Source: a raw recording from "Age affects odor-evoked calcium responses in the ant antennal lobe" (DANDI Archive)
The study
The authors image odour-evoked calcium signals in the antennal lobe of living clonal raider ants (Ooceraea biroi) and ask whether odour coding differs between nurse-like ants about two weeks old and forager-like ants about two months old. Ants received five general odorants, two alarm pheromones or paraffin oil solvent; odours were at 3% or 48%.

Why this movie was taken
It is one of many trials, not selected for its content. A 16-day-old clonal line B worker received 48% 3-hexanone, a general odorant, triggered from 2.4 to 7.4 s. GCaMP6s reports calcium in Orco-positive olfactory sensory axons in glomeruli. Right lobe; up is lateral, right is anterior, but the picture may be rotated or mirrored. Top: mean of 4 planes, 25-70 µm deep; bottom: 4 planes, 85-130 µm. Left: fluorescence, with separate contrast for each row; right: dF/F against the first 3 volumes (dark grey no change, brighter a rise, black a fall). 40 volumes, 1.21 s apart, 0-47.18 s; 0.385 µm per pixel. Only 8 of 33 planes are used, so some glomeruli are missed. Planes were aligned in x and y only; depth shifts can cause flicker or lobe-wide mottling, and bleaching slow dimming.

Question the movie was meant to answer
Does calcium in the sampled glomeruli change around the 3-hexanone stimulus in this young ant, and if so where and when?

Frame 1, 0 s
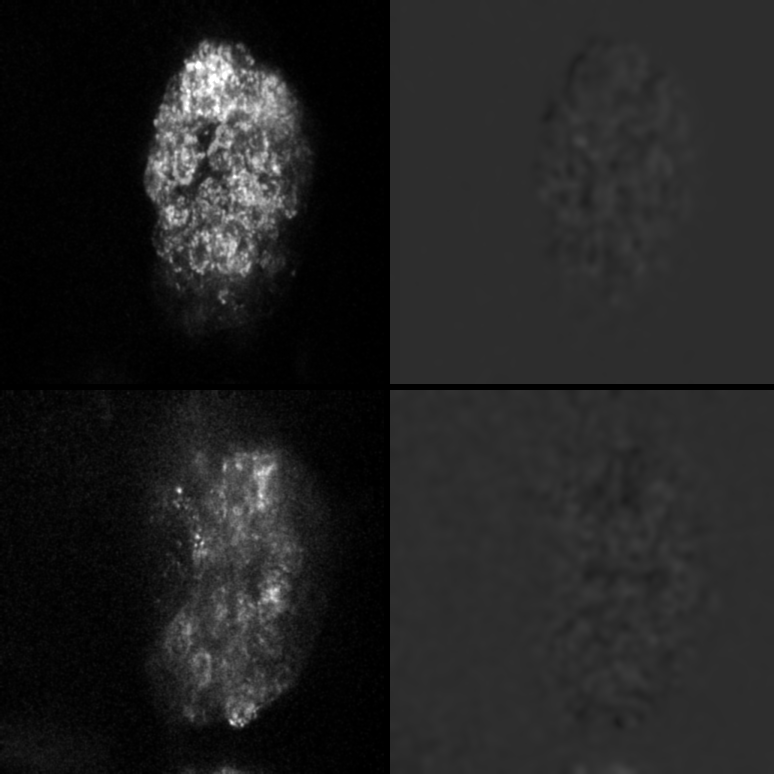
The antennal lobe is the ant's first olfactory relay, and here its sensory axon terminals are at rest before the odour arrives. In insects, neurons sharing an odorant receptor generally converge on the same glomerulus; clonal raider ants have about 500. Odorant opens receptor-Orco cation channels in the antenna, spikes travel down the axons, and calcium entering their terminals drives transmitter release onto projection neurons and local interneurons. GCaMP6s sits only in the Orco-positive axons, so it reports this sensory input, not the lobe's output.

The axons fill the shallow lobe with tightly packed, rounded glomeruli. Several have brighter rims, probably where terminals are densest, while the dark cleft between clusters lacks labelled axons. Deeper glomeruli look dimmer and less distinct, at least partly because tissue scatters light; this brightness reflects sensor amount and depth as well as resting calcium.

3-Hexanone, a six-carbon ketone, will test which sampled glomeruli receive its input. For now no glomerulus stands out in dF/F at either depth: the close-up of the deep planes has only faint, fine mottling, consistent with noise or slight movement. This volume belongs to its own baseline, so near-zero change is expected and does not rule out steady spontaneous firing.

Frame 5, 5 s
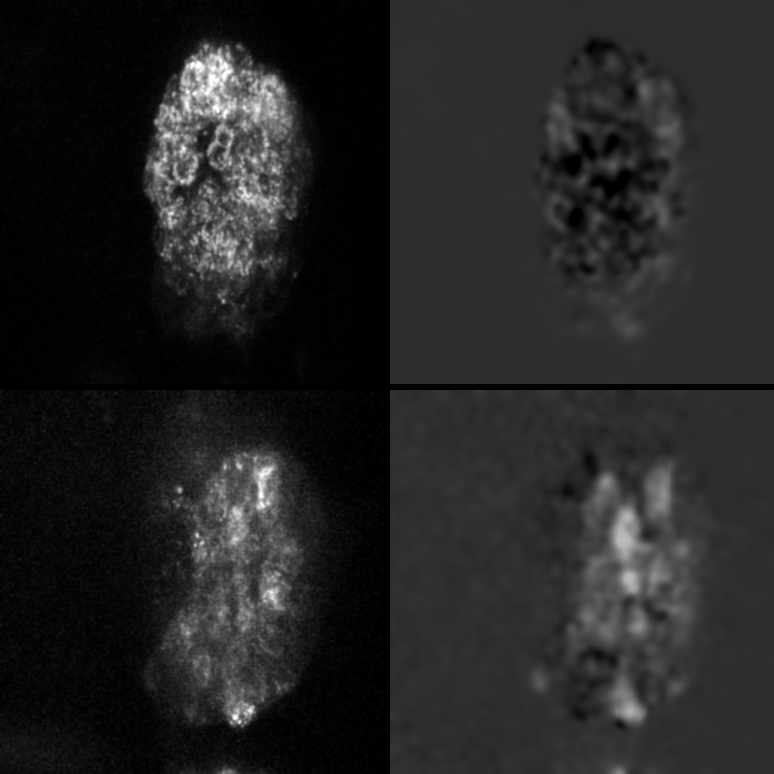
The 3-hexanone input has probably reached the lobe: calcium rises in the sensory terminals of many deep glomeruli. The clearest rises, about 70%, are in two central glomeruli, which also brighten in raw fluorescence; an elongated glomerulus near the anterior-lateral edge, the medial tip and a posterior-lateral group follow at roughly 30-45%. None had risen clearly in the first volume after the trigger, so the response starts between about 1.2 and 2.4 s after it. That lag probably combines odour travel to the antenna, receptor activation and the slow rise of GCaMP6s. At 48% odour, weakly tuned receptors could also be recruited, perhaps explaining the fainter surrounding rise.

Movement contributes too. The shallow lobe turns into mixed rises and falls as its glomerular outlines change, and weaker mottling was already there before the odour, so depth shift explains these falls better than inhibition of the axons. The rise at the medial tip lies on an already bright, slightly displaced cluster, so it is less secure. Whether the deep glomeruli decline after the odour ends will help separate calcium from displacement.

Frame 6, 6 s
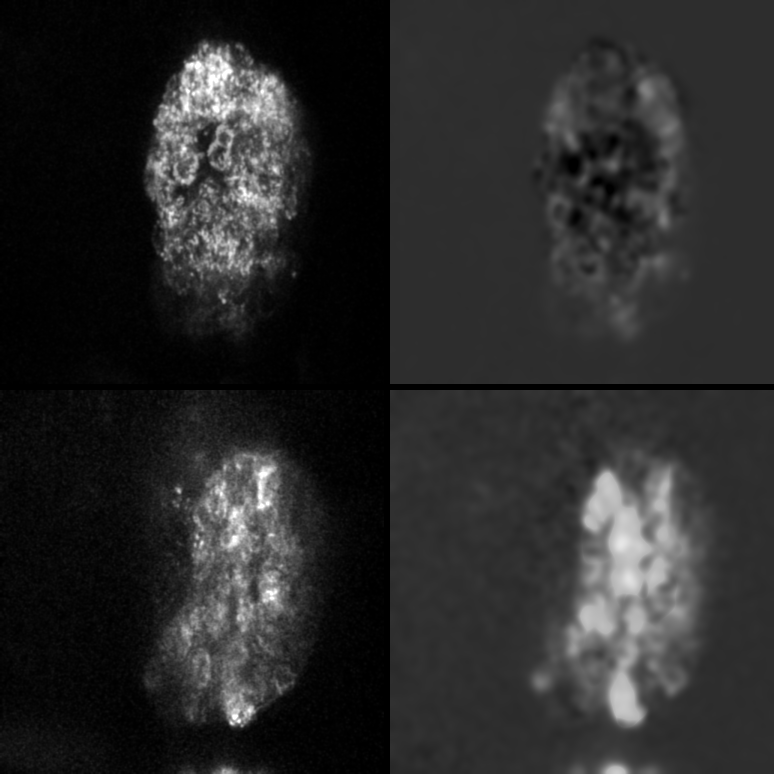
The sensory input to the deep glomeruli is still building while the odour is on, about 3.6 s after the trigger. In one volume the rise in the two central glomeruli more than doubles and they nearly merge into a column. A posterior-lateral group, weak before, now responds strongly, and a more medial posterior cluster joins it. Continued spiking probably keeps loading calcium into these terminals faster than they clear it, with slow GCaMP6s adding to the ramp. Different growth among glomeruli could reflect receptor tuning: the elongated anterior-lateral glomerulus also gains, but only from roughly 40% to nearly 70%. Scattered fluorescence may blur neighbours together.

Raw outlines stay nearly in place, so calcium explains this surge better than displacement. The medial tip also strengthens, making a real response there more likely. In the shallow lobe, central falls persist, but rises along the edges and in the weakly labelled medial part spread to more than twice their previous extent. These may be shallow axons beginning to respond, or light from the deep response leaking upward.

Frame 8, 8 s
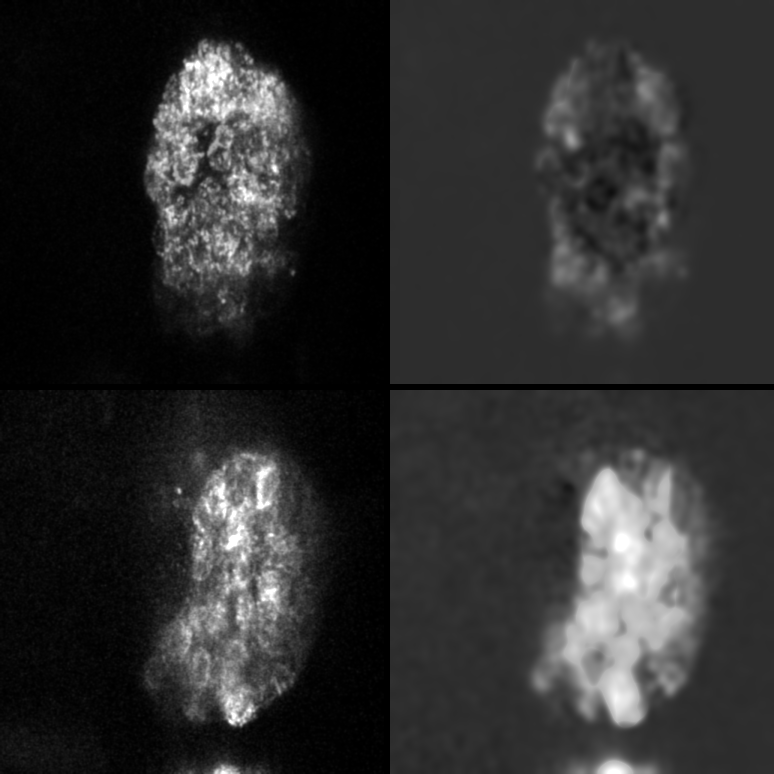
The deep sensory axons carry calcium higher and across more glomeruli, and about 1.1 s after the odour command ended they have not begun to recover. Lingering odour, continued firing after the valve closes and slow GCaMP6s could each sustain this. Most of the spread comes in the first of the two volumes; the second mainly fills in. Two central glomeruli remain strongest, close to the ceiling of the dF/F scale, while anterior ones that were weak at 6 s now join the posterior and medial groups.

The early responders still lead, as expected if strongly tuned inputs rise first and weaker ones follow at 48% odour. Scattered or out-of-focus light probably widens the apparent response, so the bright area overstates the number of active glomeruli. A posterior-medial patch stays low, so the rise is not uniform.

The shallow lobe brightens too. Its central fall softens as glomerular outlines return toward their starting pattern, so displacement explains that fall. Yet the lobe as a whole is now about 11% above baseline, and its weakly labelled medial part about 40-55%. A shift would be expected to trade rises for falls, so shallow axons probably receive 3-hexanone input as well, although glow from the deep planes may add to it.

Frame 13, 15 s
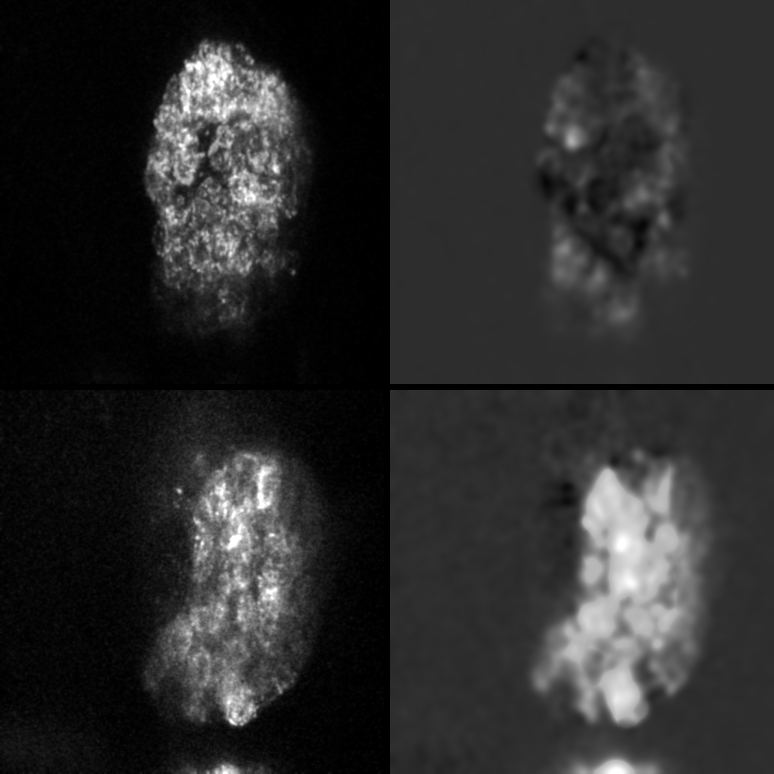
The deep sensory terminals have passed their peak and begun a slow, nearly parallel recovery. The broad rise holds until about 10-11 s; by 15 s most glomeruli, strong and weak alike, have lost roughly a fifth of their peak. About 7 s after the odour command ended, the two central glomeruli, the posterior-lateral group and the medial tip are still strongly raised, and the anterior-lateral glomerulus stays near its own lower maximum. As the haze between them recedes, separate rounded glomeruli stand out, supporting the idea that blurred light widened the earlier response.

Terminals probably clear calcium by pumping it out and buffering it. Slow GCaMP6s decay alone would probably not hold the strongest signals this high, so lingering odour or continued firing likely contributes. Sensor saturation is a weaker explanation, because the deep lobe shone about twice as brightly in another 3-hexanone trial on this ant.

The shallow lobe follows the same course: its net signal peaks about 12% above baseline near 10 s and has fallen to about 5%. Falls reappear toward the posterior edge and medially, fitting movement. One small posterior spot stays about 60% above baseline and is probably a responding glomerulus.

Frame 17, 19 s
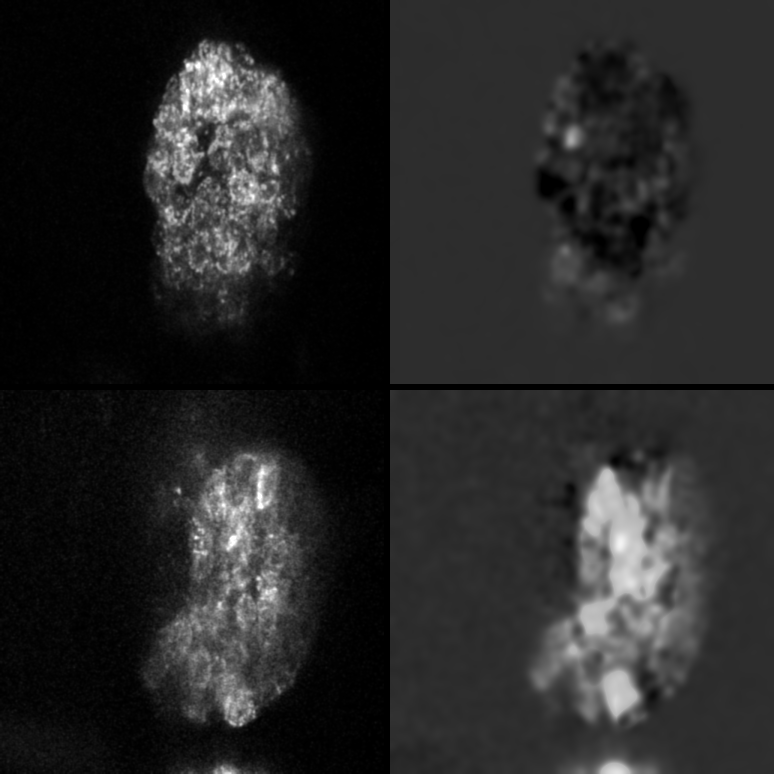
The deep sensory terminals keep clearing calcium, anterior glomeruli fastest, so the response is contracting to a persistent core. By about 12 s after the odour command ended, the anterior glomeruli have lost about half of their peak, the central and posterior-lateral ones nearer two fifths. The two central glomeruli, the posterior-lateral group, a more medial posterior cluster and the medial tip remain clearly raised. Such long persistence strengthens the case for lingering odour or continued firing in strongly driven axons, though slow clearance remains possible.

An anterior-medial glomerulus loses signal in its middle while its rim stays raised. In hornets, sensory axons enter glomeruli through the outer rim with claw-like endings (PMC5469875), so a similar layout may be emerging as scattered light recedes. A depth shift could draw the same ring.

The shallow lobe drops from slightly above to about 7% below baseline, and new falls flank the deep medial tip; movement, bleaching or reduced calcium could contribute. One shallow volume near 16 s is strongly mottled and then recovers, a brief displacement. The small posterior spot dims by about a quarter in that volume but never disappears, so it depends only partly on focal depth.

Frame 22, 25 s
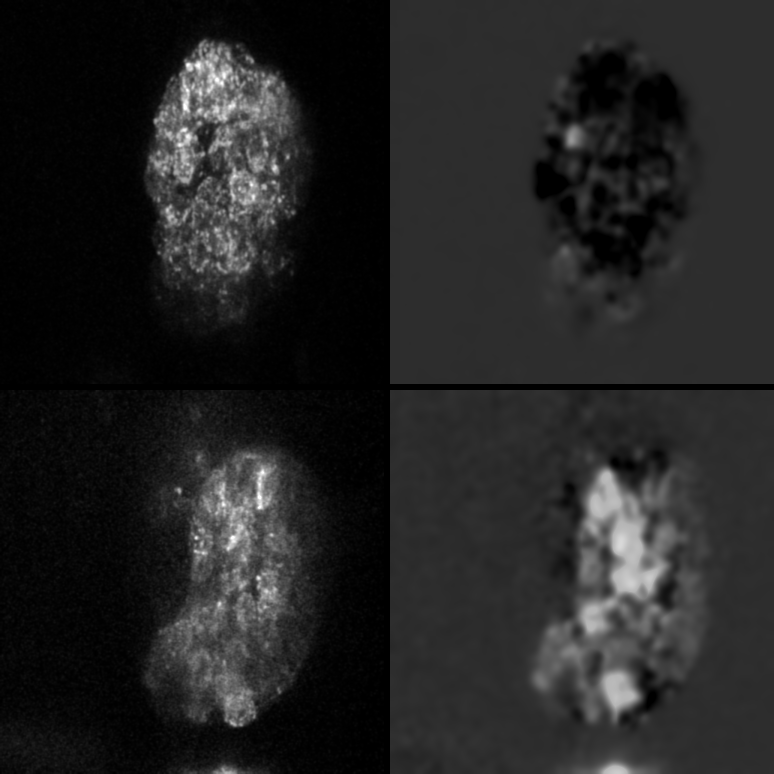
The deep sensory terminals are still slowly losing calcium, with no new burst of input. About 18 s after the odour command ended, the two central glomeruli, the posterior-lateral group and the medial tip remain clearly raised. The central rise has softened to about two fifths of its peak, and gaps now divide the column it formed with its neighbours. The more medial posterior cluster declines at the same pace as the central pair, the medial tip a little faster and the anterior glomeruli fastest. Strongly driven axons are probably still firing to lingering 3-hexanone or clearing a large calcium load; this trial cannot separate the two.

In the shallow lobe, falls deepen and spread fairly steadily to nearly all regions, reaching about 16% below baseline, while raw outlines shift little from one volume to the next. In a trial with an alarm pheromone on this ant, the shallow lobe had dimmed only about 4% by this time, so bleaching alone probably does not account for the fall; slow depth drift or reduced spontaneous firing could add to it. If such dimming also reaches the deep planes, it exaggerates their recovery. The small shallow posterior spot persists through every volume but weakens, so a modest calcium response there remains likely.

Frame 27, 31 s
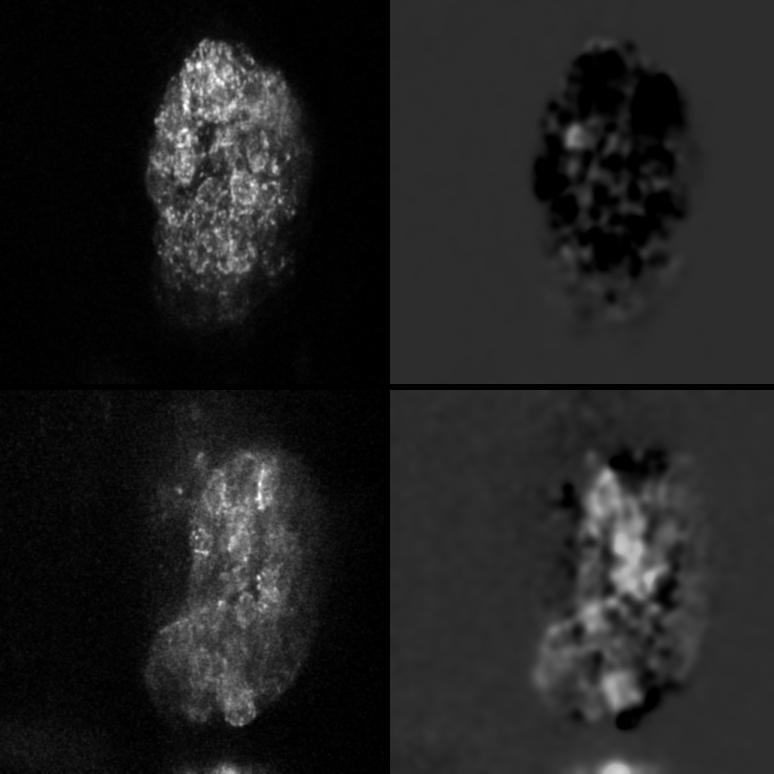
The deep sensory terminals are still unloading calcium at a steady pace, the strongest responders along with the rest. About 24 s after the odour command ended, the two central glomeruli still lead, but their raised area has narrowed. Over the last 6 s the central glomeruli, the posterior-lateral group and the more medial posterior cluster have each lost a little over a third of their remaining rise, whereas the medial tip has lost about half. The loss is gradual, with no second rise, as expected if lingering 3-hexanone and receptor firing are waning or a large calcium load is slowly being cleared. The faster loss at the medial tip, where falls are growing beside it, suggests that displacement adds to calcium clearance there.

Part of the posterior-lateral group now keeps a raised rim around a dimmer middle. This fits the rim-rich axon layout suggested earlier, though a small depth shift could produce the same ring.

Falls grow at the lateral margin, and the shallow falls deepen slightly. Slow drift and bleaching fit these better than inhibition, and they probably exaggerate the deep recovery. The small shallow posterior spot persists, a little weaker.

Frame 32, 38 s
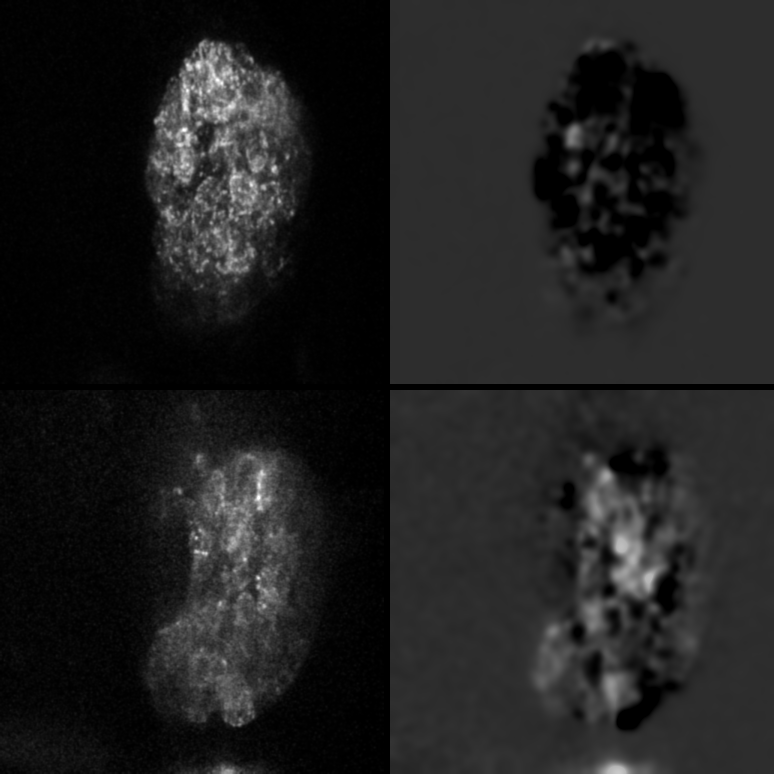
The deep sensory terminals are still returning toward rest, slowly and without renewed input. About 30 s after the odour command ended, the strongest rise has shrunk to a compact spot in the more lateral central glomerulus, while its neighbour, the posterior-lateral group and the medial tip have all dimmed further. The more medial posterior cluster is now only faintly raised. GCaMP6s normally decays within a few seconds, so sensor kinetics alone cannot explain this tail; lingering 3-hexanone, continued firing or slow calcium clearance probably contributes.

Some of the remaining signal may not be calcium at all. A small bright patch on the anterior side of the central group sits directly against a fall, a pairing expected from displaced axons, and the fall beside the medial tip keeps spreading over its rise. As the response wanes, these residues weigh more heavily, so the tail is less reliable than the earlier peak.

The shallow lobe barely changes, and its small posterior spot weakens slightly.

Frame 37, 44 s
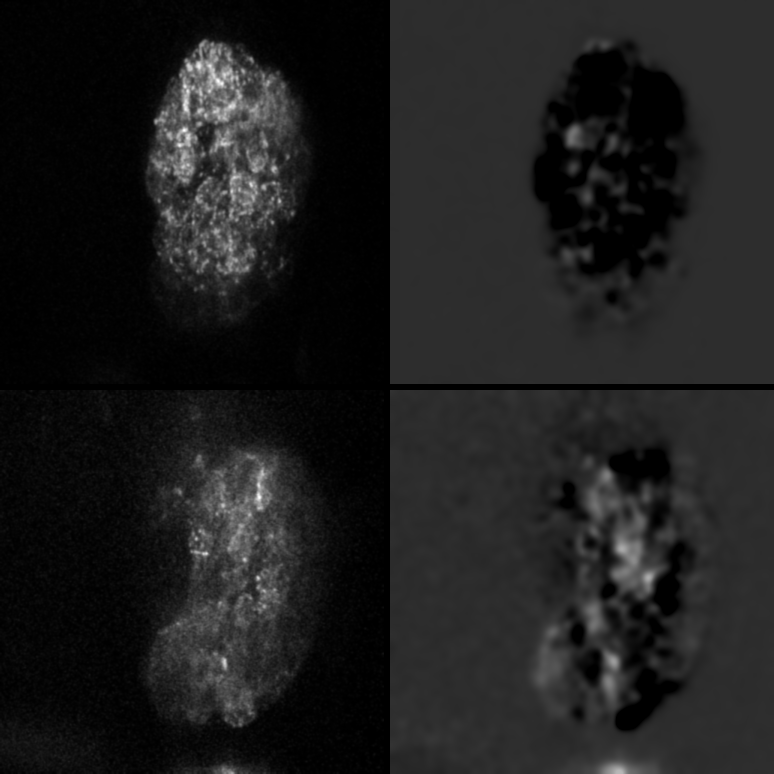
The deep sensory terminals keep drifting toward rest, about 36 s after the odour command ended, and most deep glomeruli are now at or below their starting level, but displacement accounts for much of what changes. The compact peak in the more lateral central glomerulus has softened, and the posterior-lateral group has dimmed again. The more medial posterior cluster holds a faint rise. No glomerulus shows a convincing new response, so waning receptor firing or slow calcium clearance still fits the remaining central signal.

The medial tip behaves differently. Between about 39 and 41 s its broad rise shrinks to a narrow streak, falls enlarge on its anterior side, and a small spot that was already faint in the raw signal brightens and sharpens, then stays. Calcium clearance alone would not dim one area while sharpening another beside it, so axons have probably shifted in depth; a local calcium rise in a few terminals is possible but less likely.

The shallow lobe dims only a little further, its posterior spot slightly weaker.

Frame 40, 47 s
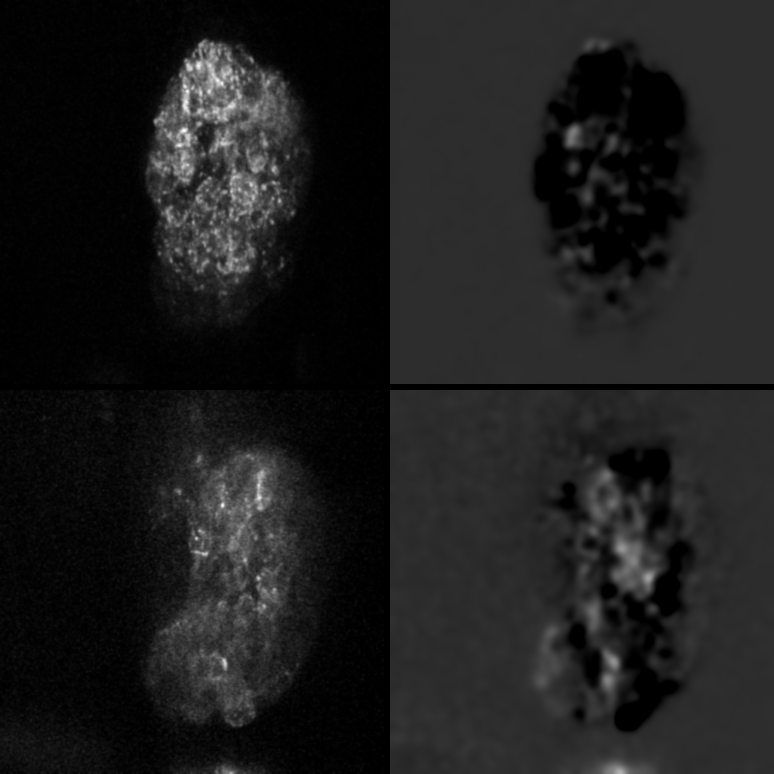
Most deep sensory terminals have returned to or below their starting level, almost 40 s after the odour command ended, and only a small central core is still raised. The two central glomeruli soften slightly, their brightest parts about 25-35% above baseline. The posterior-lateral group keeps a weakly raised rim around a dimmer middle, and the more medial posterior cluster fades toward its edge. Because drift and probably bleaching lower the signal, an apparent return to baseline does not prove that calcium is back at rest. The streak at the medial tip and the falls beside it hold their positions, as expected after a lasting depth shift. The shallow lobe is essentially steady, its posterior spot weak.

Across the trial, 3-hexanone most convincingly drives calcium into axons of many deep glomeruli, beginning within about 2.4 s of the trigger, peaking near 8-11 s and leaving a central tail. The shallow lobe probably responds weakly at the same time. Lingering odour, continued firing or slow calcium clearance could sustain the tail, with displacement adding to it. The later shallow falls do not establish inhibition. One trial, without a solvent comparison and with few planes, cannot show how selective this pattern is.

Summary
Odorant opens receptor-Orco channels in antennal sensory neurons, and their spikes load calcium into axon terminals, which signal to the antennal lobe's projection neurons and interneurons. GCaMP6s reports only this sensory input. At 0 s no glomerulus stood out. By about 5 s, within 2.4 s of the trigger, calcium rose in many deep glomeruli, most clearly two central ones, and by 6 s the central and posterior-lateral ones surged. The response was broadest around 8-11 s, after the odour command ended at 7.4 s; lingering odour, continued firing and slow sensor kinetics could all extend it. The shallow lobe brightened in step, by about 12% overall and about half in its medial part.

Nearly all deep glomeruli then declined together, the anterior ones fastest from about 15 s, leaving by 19 s a core of two central glomeruli, the posterior-lateral group, a medial posterior cluster and the medial tip. The central rise halved about 14 s after its peak and remained as a small core at 47 s, when most other deep glomeruli were at or below their starting level. Late on, displacement and probably bleaching distorted the signal, especially at the medial tip. The shallow lobe ended about 27% below baseline, which does not establish inhibition of the axons.

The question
Largely answered for the deep planes. Calcium very probably rises in the sampled deep glomeruli around the 3-hexanone stimulus: dF/F is flat at 0 s, clear at 5 s, strong at 8 s and contracting by 19 s. The central glomeruli and posterior-lateral group are the most secure responders, because they also brighten in raw fluorescence largely in place; the anterior-lateral glomerulus follows the same course at lower strength. The medial tip probably responds early, but its late signal is unreliable. The shallow planes probably respond weakly, most clearly medially and in one posterior spot, though light from the deep planes may contribute. Scattered light hides the exact number of responders, and the 38 and 47 s frames mix residual calcium with displacement.

Other trials help. A second 3-hexanone trial on this ant gives a larger deep and shallow rise starting in the same volume, also with a long tail, and two other ants respond deep from about 5 s. An alarm-pheromone trial on this ant shows no overall deep rise at 5-6 s and a weaker, later one, so air flow alone is unlikely to explain the early rise. A solvent trial would still be needed to exclude it.

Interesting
1. The central glomeruli stay raised almost 40 s after the odour command ended. Strongly driven neurons may keep firing to retained 3-hexanone, or their terminals may clear calcium slowly. I am fairly sure of a long tail, but not of its cause or its size at the end. Measuring odour with a photoionisation detector, recording antennal spikes and testing lower doses would help.

2. A structure just medial to the lobe, cut off by the image edge, starts to brighten by 5-6 s, peaks near 11-12 s and stays raised at 47 s. It could be labelled axons outside this lobe, perhaps in the opposite one, responding too. Confidence is moderate that it responds, because it follows the lobe's time course and also brightens in this ant's two other trials examined; it dips during a brief displacement near 16 s, so movement affects its size. Its identity is a guess. A wider volume and stimulation of one antenna would test this.

3. The posterior-lateral group ends with a raised rim around a dimmer middle, so calcium input may be concentrated in the glomerular rim, as the rim-entering sensory axons of hornets would suggest (PMC5469875). Confidence is low to moderate, since a depth shift makes similar rings. Finely spaced planes, three-dimensional alignment and later staining of axons and synapses would decide.

4. The shallow lobe falls well below baseline after its rise. In the alarm-pheromone trial on this ant it dimmed only about 10% in 47 s, so bleaching alone probably does not explain 27%. Depth drift or reduced spontaneous firing after a strong odour could add to it, and confidence in either is low. A solvent trial and a calcium-independent marker in the same axons would separate them.

